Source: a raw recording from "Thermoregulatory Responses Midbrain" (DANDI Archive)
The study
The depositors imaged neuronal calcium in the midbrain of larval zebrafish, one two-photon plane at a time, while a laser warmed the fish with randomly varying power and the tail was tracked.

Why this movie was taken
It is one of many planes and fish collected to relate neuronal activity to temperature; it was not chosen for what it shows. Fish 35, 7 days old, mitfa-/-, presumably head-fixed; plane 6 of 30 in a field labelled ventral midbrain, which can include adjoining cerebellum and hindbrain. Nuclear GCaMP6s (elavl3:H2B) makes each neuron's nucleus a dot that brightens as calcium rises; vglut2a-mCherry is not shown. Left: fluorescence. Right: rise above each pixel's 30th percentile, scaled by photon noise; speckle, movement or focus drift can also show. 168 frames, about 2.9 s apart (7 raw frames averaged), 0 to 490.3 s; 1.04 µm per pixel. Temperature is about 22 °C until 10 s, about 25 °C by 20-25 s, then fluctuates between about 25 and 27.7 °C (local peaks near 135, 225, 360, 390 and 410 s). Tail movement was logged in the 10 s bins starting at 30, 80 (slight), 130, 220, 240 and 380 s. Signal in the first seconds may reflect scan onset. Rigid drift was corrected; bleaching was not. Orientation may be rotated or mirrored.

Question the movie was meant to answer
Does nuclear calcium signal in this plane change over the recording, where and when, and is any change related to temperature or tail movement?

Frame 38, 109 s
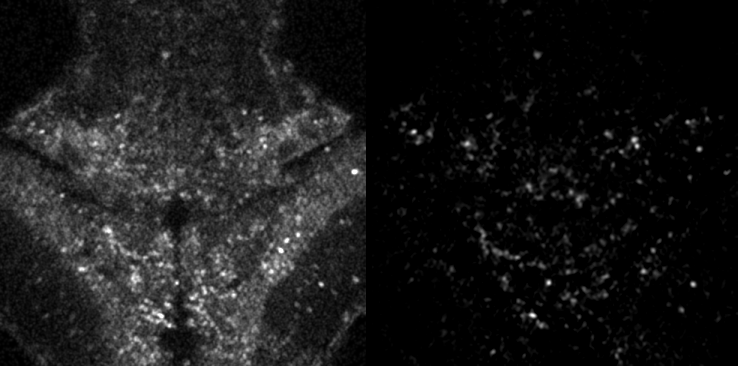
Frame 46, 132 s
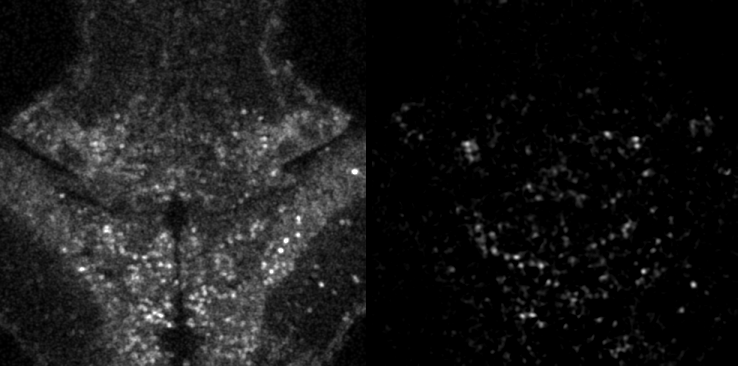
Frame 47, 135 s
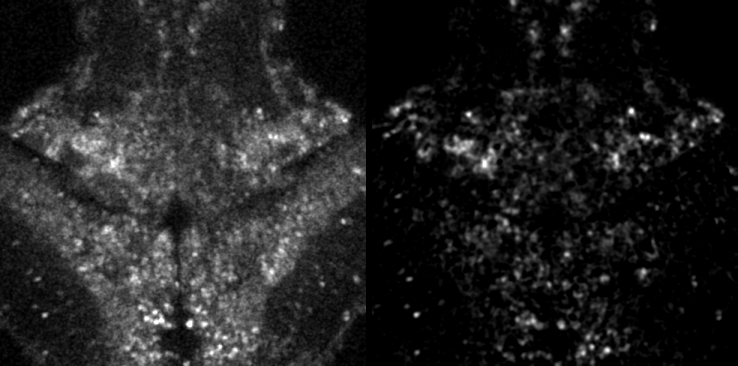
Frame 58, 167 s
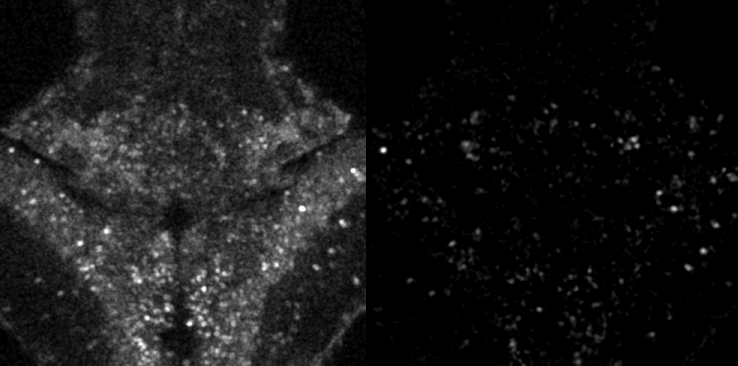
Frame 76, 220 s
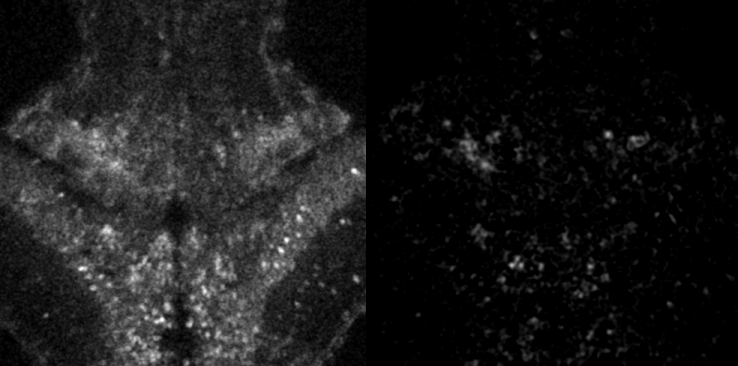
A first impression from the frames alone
Outer tectal neurons brighten repeatedly as the fish cools, without logged swimming. Seen: many nuclei at the outer band ends rise near 65, 182, 211, 300, 323, 349, 376, 404, 425 and 448 s and are quiet around warm peaks (for example 194-203, 288, 361, 385 and 411 s). The summary measured a correlation of about 0.7 with the rate of temperature fall about 6 s earlier, and 26 of 34 nuclei shared the relation. No clear example lies in a bin with logged movement. Knowledge: nuclear GCaMP6s is slow, so part of the lag is sensor delay. Inference: a cooling (OFF-type) thermal signal reaches a region usually treated as visual. It could tell a fish that it is leaving heat. Heat-driven focus change remains the main rival, but here many nuclei rise together without neighbours being lost in exchange.

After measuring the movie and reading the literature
Outer midbrain neurons track cooling rate
In one young zebrafish warmed by a heat laser of fluctuating strength, a patch of neurons at the outer edge of each side of the midbrain brightened several seconds after the modelled temperature began to fall and dimmed after it rose, and this did not depend on swimming.

What cannot be tested here comes first: heat and laser light come from one command, temperature was computed from laser strength, the mCherry channel is missing, and no atlas registration is available. Cause and region name are therefore inferred.

What is seen is strong. In the main movie, nuclei at the outer ends of both midbrain cell bands rise several seconds after temperature starts to fall and dim after it rises. Their pooled trace follows the rate of cooling with r = 0.84 at 8 s; shifted traces reach at most 0.26. It predicts held-out halves, and 42 of 48 nuclei beat their own shift threshold. That threshold is lenient: 110 of 460 nuclei elsewhere pass too. At r above 0.4 the contrast is clearer, 28 of 48 against 32 of 460. The response is also incomplete: after 18 cooling episodes the signal reaches one standard deviation in 11.

Could handling of the data have made it? Seven raw frames were averaged, which blurs timing by about 3 s but cannot create a patch locked to temperature. I used the fluorescence panel, not the baseline-subtracted one. The effect stays without detrending and without clipped nuclei. It is a single plane, not a projection. Focus drift is the serious artefact: left-side shift and sharpness do correlate with the signal. Yet partial correlations remain 0.68 and 0.77 with shift, sharpness and brightness of other regions removed, spots sit on nuclei without dimming partners, and neuropil and skin barely change. Surrounding rings share the signal, and single-nucleus correlations fall when they are subtracted. Removing swim periods raises the correlation to 0.87.

Rate fits far better than level (0.854 against 0.483). Whether cells are excited by cooling, suppressed by warming, or both is open: both fits best here, but cooling alone fits equally well in two other fish.

Does it repeat? Cooling-rate nuclei do, in 5 of 5 other movies by split-half selection. The bilateral outer location does not do so reliably: with one common rule it appears on both sides in 1 of 5, and on the right only in four. My earlier hand-placed boxes gave a kinder picture. Planes differ in depth, so this limits rather than refutes.

The nearest paper, and the source, is PMC10310322, which I opened. It already describes falling-temperature neurons, enriched in forebrain, and cold-excited ones in mid- and hindbrain. Its figures, which I could not see, may include these cells. What is left as possibly new is the compact bilateral outer midbrain patch in this fish: a localised case of a known cell type.

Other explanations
1. Loss of laser light (visual or other light-OFF signal), about 0.10. Not separable by design: light and heat share one command. Laser-like mixtures fit worse (0.52-0.81 vs 0.854) and approach it only when the derivative dominates, but an adapting light-OFF signal would look like a derivative.
2. Heat-driven focus shift or expansion, about 0.07. For: left vertical image shift correlates 0.39 with the signal (SD 0.23 px); sharpness 0.48 left, 0.28 right; left partial r falls to 0.68. Against: partial r stays 0.68 and 0.77 with shift, sharpness and brightness removed; no dimming partners; neuropil and skin at most 2%; source stabilised scans. The decisive mCherry test cannot be run.
3. Temperature dependence of GCaMP brightness, <0.02: median of all nuclei 0.04; level fits poorly.
4. Swimming or arousal, about 0.03: swims fall mostly on warming, but removing them raises r to 0.87. Some non-thermal shared activity remains (residual left-right r 0.27).
5. Warming suppresses ongoing tectal activity, rather than cooling exciting it: a variant of the best explanation; 0.731 alone, not excluded as a component.

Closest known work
PMC10310322 (opened), nearest: the source paper. Same: same dataset; neurons tuned to falling temperature (cluster 4) and to cold (cluster 12, mid- and hindbrain). Differs, and what is left as new: a compact patch at both outer ends of the midbrain band following cooling rate in one fish; the paper's text stresses forebrain for the falling-temperature type and names no such patch.
PMC11105118 (opened, passages): review; zebrafish thermosensory neurons non-adapting, fast-adapting features computed later; fish cold sensor unknown. No tectal cooling signal in those passages.
PMC5777135 (search opening only, not opened): tectal role beyond vision; no temperature there.
PMC5985529 and PMC6763389 (remembered ids tried for earlier Haesemeyer papers; not in the collection, not read): earlier reports of cooling-type cells stay unchecked.

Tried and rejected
Chance from a periodic stimulus: rejected. Swim-linked cause: rejected. Cold level instead of rate: level weight -0.12 to 0.07 with both in the model. Whole-plane sensor effect: rejected. Shared background only: weakened the single-nucleus result but did not remove it. Processing: detrending, clipping and gamma tested or undone; effect stays. Late one-sidedness: not upheld. The same outer location in every fish: rejected. Lag weights of the unregularised filter in a check were erratic and not interpreted. All 10 literature searches used; none returned a paper on tectal cooling cells.

